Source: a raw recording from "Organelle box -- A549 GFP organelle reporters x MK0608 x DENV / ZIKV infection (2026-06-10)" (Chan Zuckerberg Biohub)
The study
Live A549 human lung adenocarcinoma cells carrying one GFP organelle marker and one mCherry virus reporter are imaged with or without dengue or Zika virus, and with MK-0608 (an inhibitor of viral genome replication) or DMSO vehicle.

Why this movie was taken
It is one of 15 fields of the dengue plus 30 uM MK-0608 condition, for comparison with dengue plus DMSO and with uninfected cells with either treatment. It was not chosen for what it shows. Top left: GFP-G3BP1 (stress-granule marker), maximum projection that may miss part of the cell depth. Top right: label-free phase, one plane. Bottom left: mCherry pAL40, the dengue sensor; from general knowledge, such sensors are anchored in the endoplasmic reticulum and move into the nucleus once cut by viral protease. Bottom right: merge, GFP green, mCherry magenta. Four frames, at 0, 6, 12 and 18 h after the first; filming began a few hours after virus was added, dose not given. Scale 0.352 µm per pixel. Display gamma 0.7, fixed contrast; bright parts can saturate. No bleaching, drift or focus correction. Cells can move, divide or detach unseen between frames.

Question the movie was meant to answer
In dengue-exposed, MK-0608-treated cells, do the distributions of G3BP1 and of the sensor, and the cells' appearance, change over 18 h, and if so in which cells?

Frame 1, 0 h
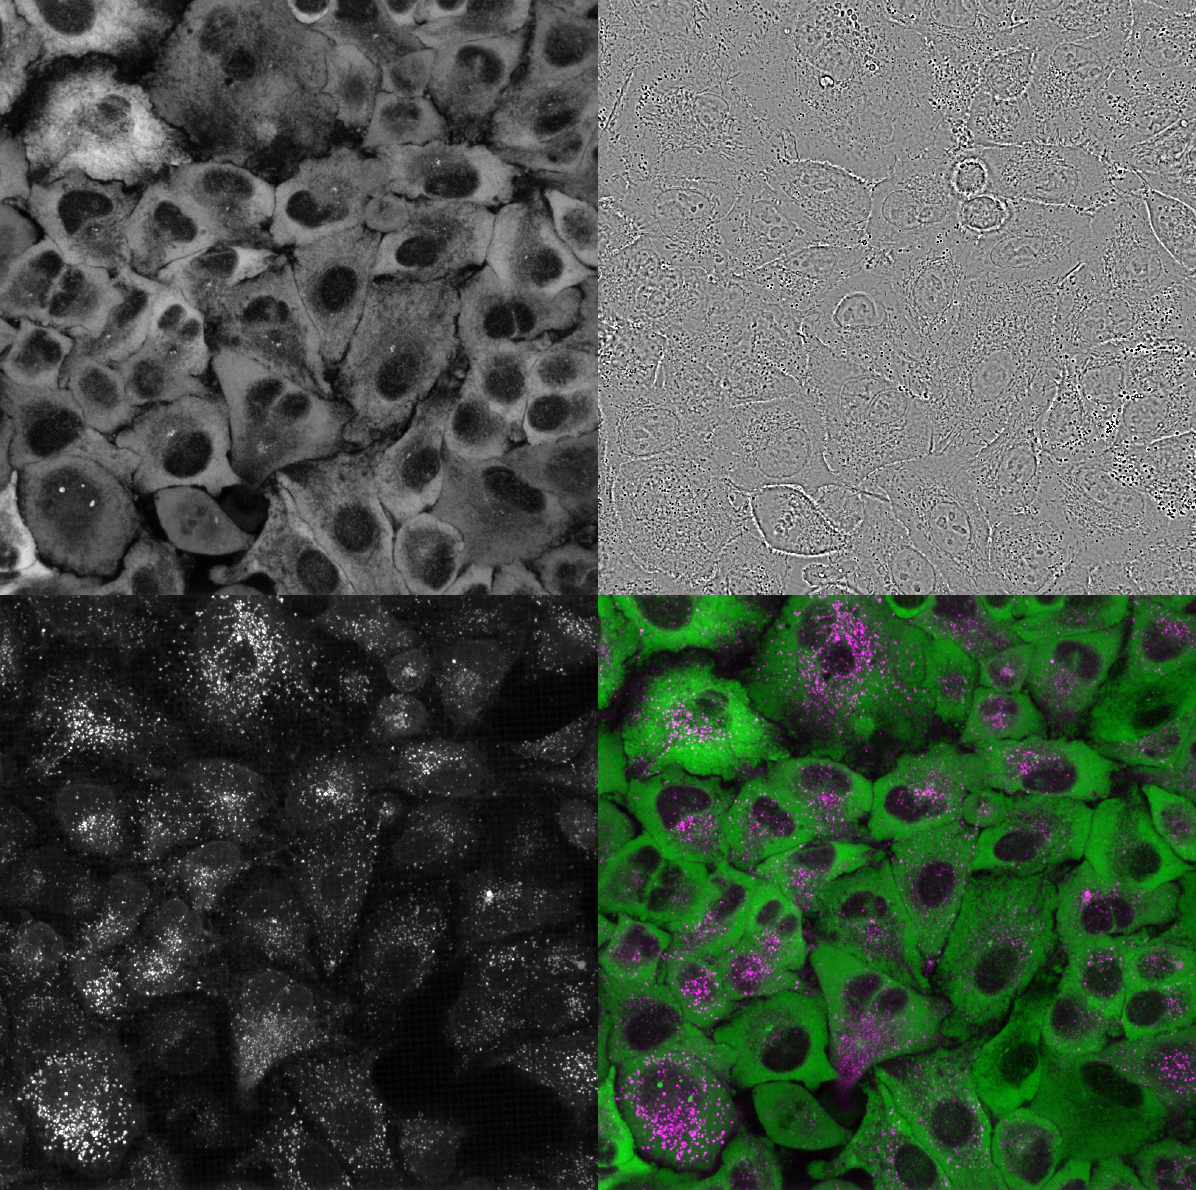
These A549 lung epithelial cells are being asked whether dengue can establish itself when its genome copying is blocked. Dengue RNA is translated at the endoplasmic reticulum into a polyprotein that the viral NS2B-NS3 protease helps cut. MK-0608, a nucleoside analogue, should hinder the viral polymerase but not entry or translation of incoming genomes, so protease should stay scarce. If made, it should release the sensor's mCherry into nuclei. G3BP1, an RNA-binding protein, normally stays dispersed in the cytosol and condenses with stalled mRNAs into stress granules when translation initiation fails; in other work, dengue suppresses this (PMC5225315).

At this point most cells look unstressed: G3BP1 fills the cytoplasm and is largely excluded from nuclei. Some cells have a few small puncta, and one large cell has two or three compact bright foci over or beside its nucleus, possibly granules or reporter aggregates. The sensor shows no clear nuclear accumulation. A faint cytoplasmic haze, with rims around some nuclei, fits uncut sensor in the ER and nuclear envelope. The brighter puncta, often clustered beside nuclei and varying greatly between cells, are probably mCherry persisting in lysosomes; uninfected cells have them too, so they do not mark infection. The monolayer is nearly confluent and mostly spread, with a few rounded cells that could be dividing or detaching. This is the baseline; infection of any particular cell cannot be judged yet.

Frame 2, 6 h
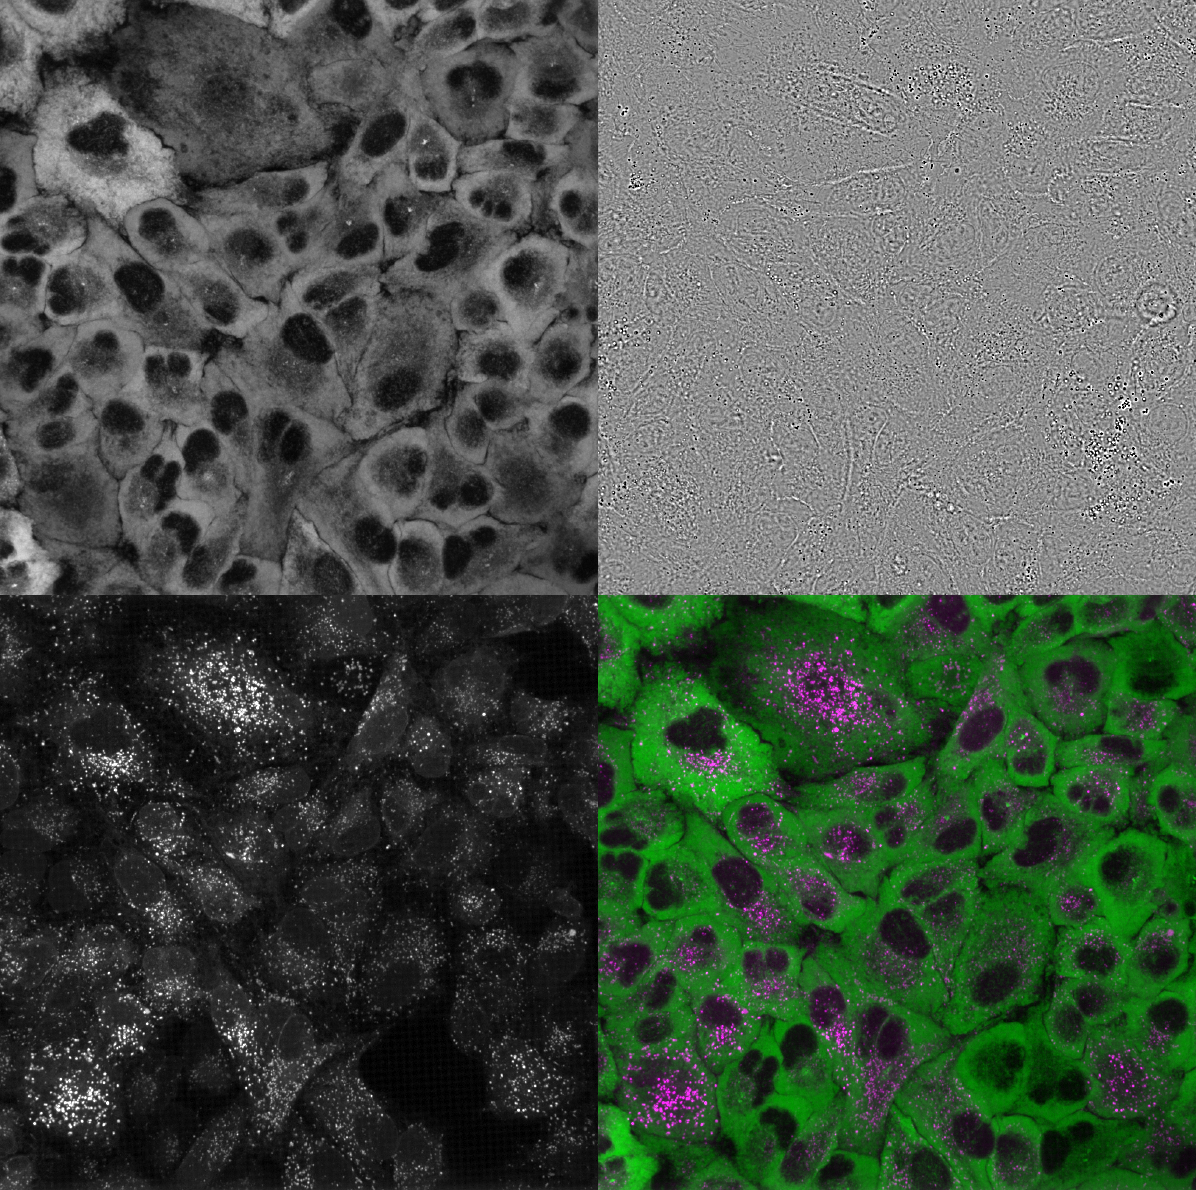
The cells have kept growing into a tighter epithelium without mounting a stress-granule response. G3BP1 remains dispersed in the cytosol and largely excluded from nuclei, with only occasional small puncta. That argues against a granule-forming stress at this moment, but not against all translational repression, because dengue can repress host translation while suppressing granules (PMC5225315). The large cell with compact G3BP1 foci at 0 h, recognisable by its dense sensor puncta, no longer shows them. They may have dissolved, as reversible granules would, or left the imaged depth, which makes a permanent aggregate less certain.

The sensor has not moved: puncta, cytoplasmic haze and nuclear rims persist, and nuclei are on average no brighter than their surrounding cytoplasm, as at 0 h and as in uninfected fields. In two dengue fields with DMSO, by contrast, many nuclei are already bright at 6 h. So this is not simply too early for the sensor to respond; protease activity is being held back here, as MK-0608 should do, with the caveat of one well per condition.

Smaller, closely packed cells now fill much of the earlier gap, probably through division and migration. The earlier rounded cells are gone, their fate unseen, and another rounded cell sits near the edge of the field. Flatter phase contrast may reflect focus.

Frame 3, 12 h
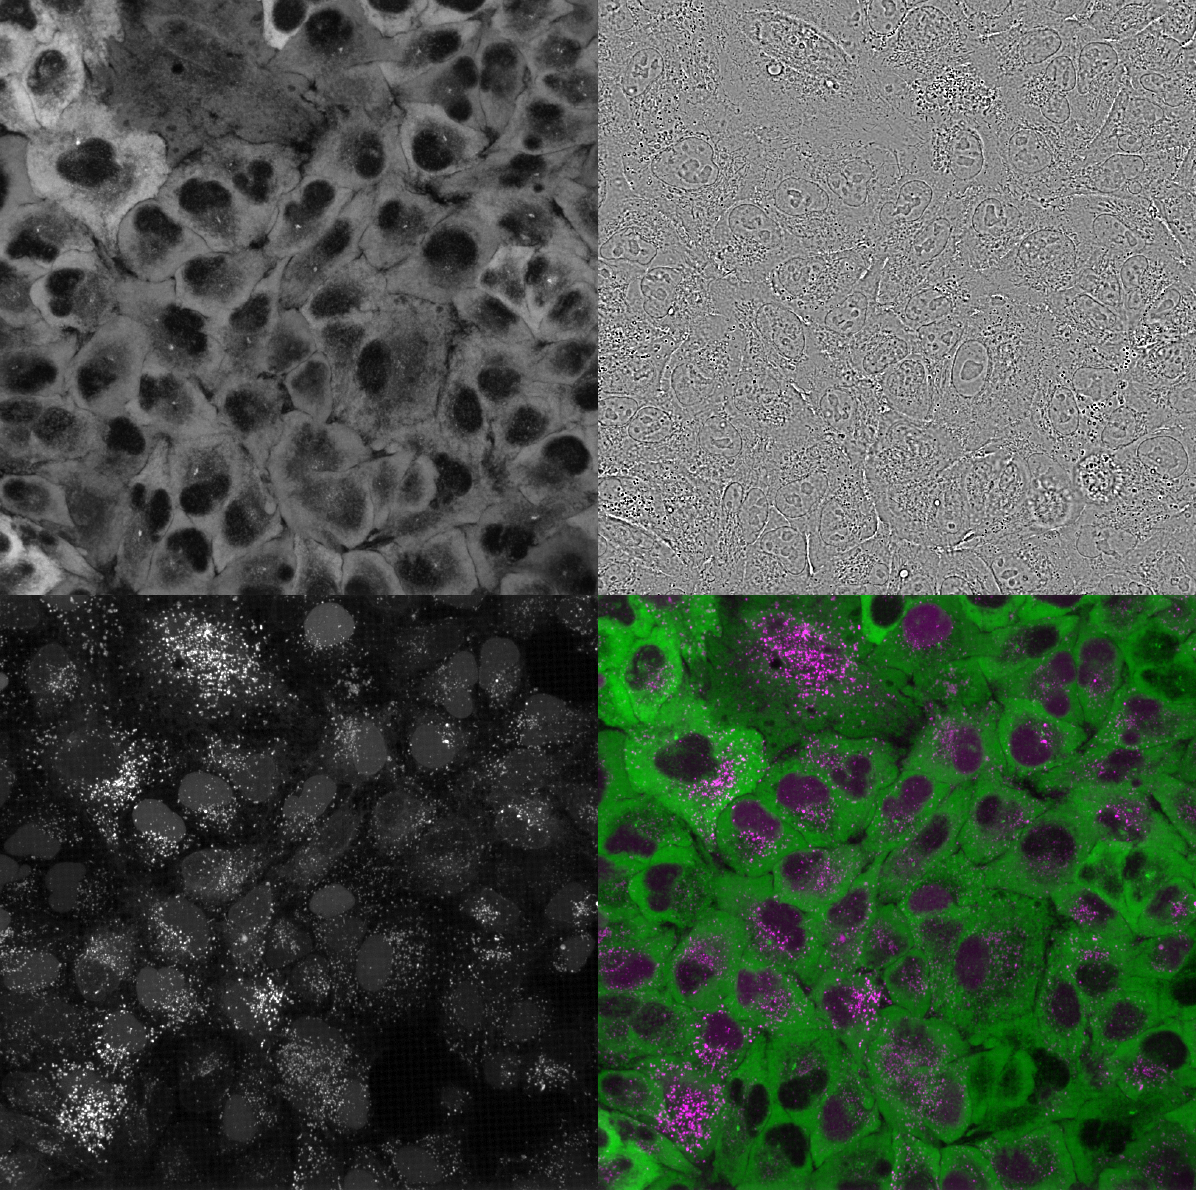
Viral protease is now probably cutting the sensor: many nuclei hold smooth mCherry clearly above their surrounding cytoplasm. By one fixed threshold about half of the measurable nuclei do so, against about a tenth at 6 h, while the cytoplasmic haze has begun to thin, as expected if membrane-held sensor is feeding the nuclear pool. Slow leakage or virus-independent processing is unlikely to explain it, because uninfected fields with either treatment show no comparable shift at this time. Nor is the drug abolishing it: the level resembles dengue plus DMSO at 6 h, so MK-0608 appears to delay the response by roughly 6 h. The protease could come from incoming genomes or from incomplete block; reported half-maximal doses for several flaviviruses, dengue included, are 5 to 15 uM (PMC4862633), not far below the 30 uM used.

The gain is uneven. The large cell rich in puncta and the bright-G3BP1 cell beside it show little, and a lower group has almost no sensor, so can hardly report.

G3BP1 stays dispersed with isolated small specks, so nuclear mCherry is not accompanied by visible stress granules. The perinuclear sensor puncta persist. The sheet remains nearly continuous, though two rounded cells with knobbly surfaces now sit on or in it, perhaps dying; their infection status is unknown.

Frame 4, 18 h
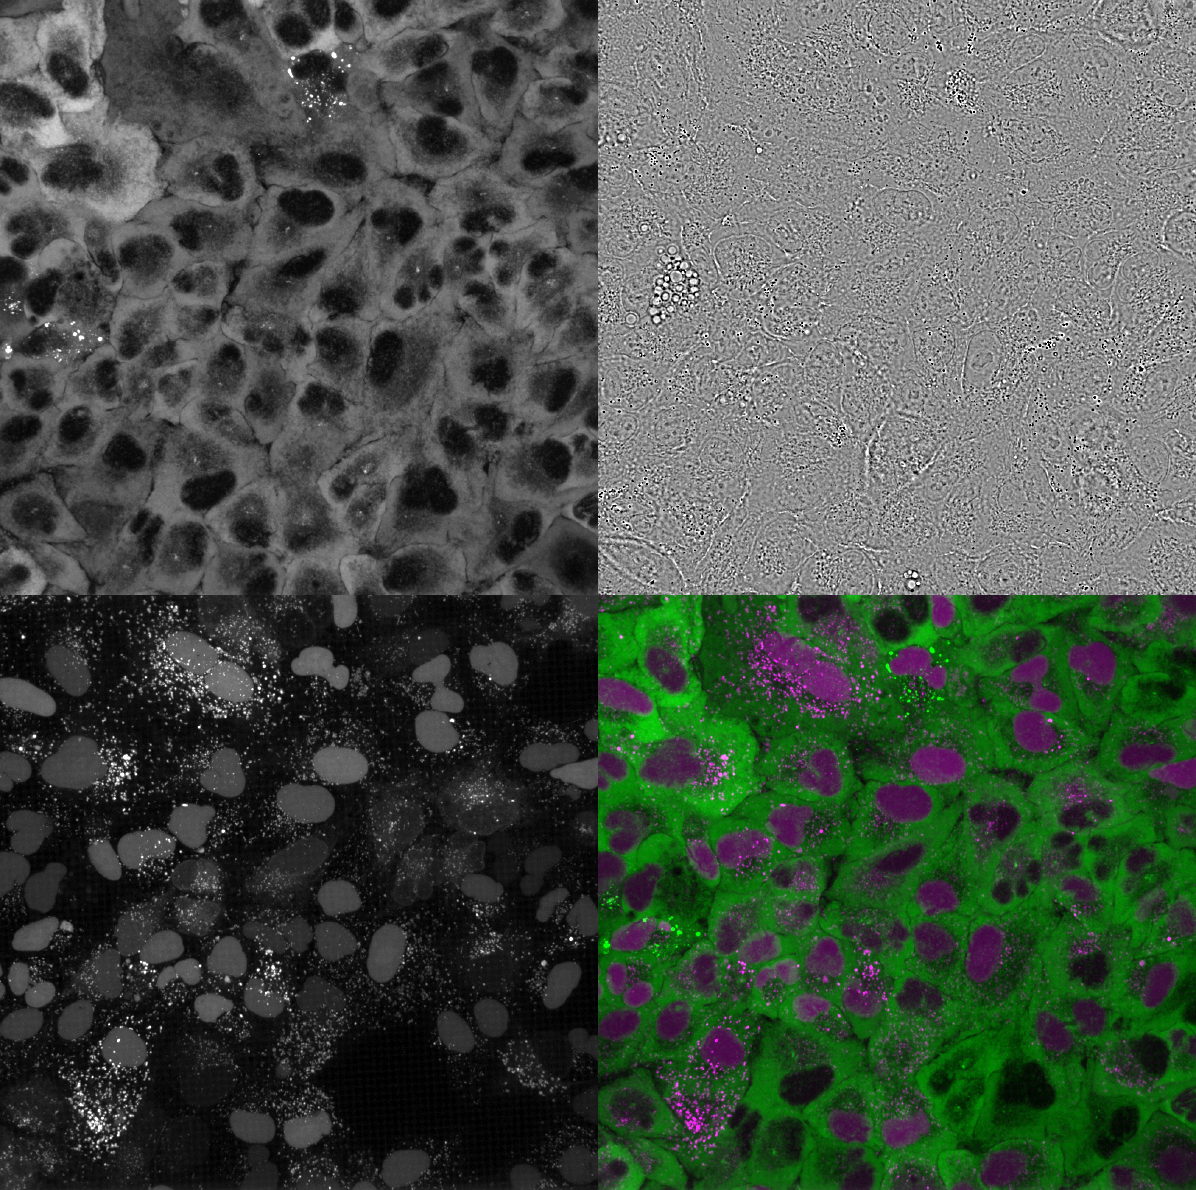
The sensor has moved strongly into nuclei, as expected when more mCherry is cut from its membrane anchor. Many nuclei now stand well above their cytoplasm, including both nuclei of the puncta-rich large cell, which lagged at 12 h. Around the brightest nuclei the cytoplasmic haze has largely gone, whereas cells with dim nuclei often keep haze and a nuclear rim, so cleavage differs from cell to cell. Uninfected fields with either treatment still show no comparable shift at 18 h, which makes dengue protease the likely cause. Two dengue plus DMSO fields reach about twice the typical nuclear signal, so MK-0608 has slowed this, not stopped it. Replication escaping the drug is likely but not proved, since released mCherry accumulates and a little long-lived protease could keep cutting. A focal shift is a weak explanation, since phase nuclei look less crisp. The sensor-poor group remains uninformative.

G3BP1 has condensed into bright cytoplasmic foci in one upper cell and a few cells at the left edge. These resemble stress granules, and at least two such cells have mCherry-positive nuclei. Similar cells are commoner with dengue plus DMSO and not seen in the uninfected fields at this time, so they are probably infection-linked. PKR sensing viral RNA could trigger them, but most mCherry-positive cells keep G3BP1 dispersed, so granules are rare or transient. A cell beside the left group holds a cluster of large refractile vesicles; it is still spread, its nucleus has only weak mCherry, and its fate is unknown. The sheet otherwise persists.

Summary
Dengue genomes are translated at the endoplasmic reticulum, where viral protease helps cut the polyprotein and should also free the sensor's mCherry to enter nuclei. MK-0608 should limit genome copying, and so the supply of protease. At 0 and 6 h, the A549 cells held the sensor in perinuclear puncta and a faint, ER-like haze with nuclear rims, without convincing nuclear enrichment, while the sheet became more tightly packed. By 12 h many nuclei had modestly gained mCherry, and by 18 h the signal was strong in many, though not all, cells. The haze faded around the brightest nuclei while most puncta persisted, so the nuclear pool probably came mainly from membrane-held sensor. Uninfected fields with either treatment showed no comparable shift, and dengue plus DMSO showed it about 6 h earlier and more strongly. G3BP1 stayed dispersed in most cells, which argues against widespread stress granules but not against repressed translation. Compact foci in one large cell at 0 h were gone at 6 h, and bright, granule-like foci appeared in a few other cells at 18 h. The sheet survived, although a few rounded cells may have been dying. The pattern indicates dengue-dependent sensor cleavage, delayed and reduced but not prevented by MK-0608; it does not measure genome replication itself.

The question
Largely answered. The sensor's distribution clearly changes: many nuclei across the sheet gain mCherry between 6 and 12 h, and more strongly by 18 h, while some stay dim and a sensor-poor lower group can hardly report. By one fixed threshold, nuclei well above their cytoplasm make up about 46% of those measured at 18 h, against about 73% in a dengue plus DMSO field and 1 to 3% in the uninfected fields. G3BP1 changes in few cells, chiefly one upper cell and a small group at the left edge at 18 h; at least two of these have mCherry-positive nuclei. Appearance changes mostly through closer packing, plus isolated rounded (12 h) or vesiculated (18 h) cells. The comparison rests on one or two fields and one well per condition, so the size of the drug effect is approximate.

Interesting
First, nuclear mCherry rises in many scattered cells within the same 12 h, not outward from a few foci, which suggests many initial infections. Its timing fits another ER-anchored dengue sensor, which began moving about 8 h after infection and did not rise in mock cells (PMC9640912). Neighbours at 18 h nevertheless range from bright nuclei without haze to dim nuclei with intact rims, perhaps through differences in dose, drug uptake or infection itself. Confidence in the pattern is good, and fair that dengue causes it. Frequent tracking, dsRNA or NS3 staining, viral RNA counts and a protease-uncleavable sensor would separate escaped replication from translation of incoming genomes.

Second, granule-like G3BP1 foci occur in only a few cells, although many have mCherry-positive nuclei. More cells show them with dengue plus DMSO, and none was seen in the uninfected fields at 18 h, though one uninfected cell had bright perinuclear foci at 0 h. Granules may therefore follow heavier infection, while being brief or suppressed by virus in most cells. I am fairly confident of the mismatch, but 6 h sampling could miss granules. Imaging every few minutes, eIF3 or TIA1 staining, and PKR knockout would test this.

Third, several cells have lobed or apparently multiple nuclei, including one upper granule-bearing cell at 18 h. Such nuclei are present at 0 h and also in uninfected fields with DMSO or MK-0608, so neither virus nor drug is needed for them; failed division or the cell line itself is more likely. Counting nuclei with DNA and lamin stains across all conditions, with division tracking, would show whether either adds to it.

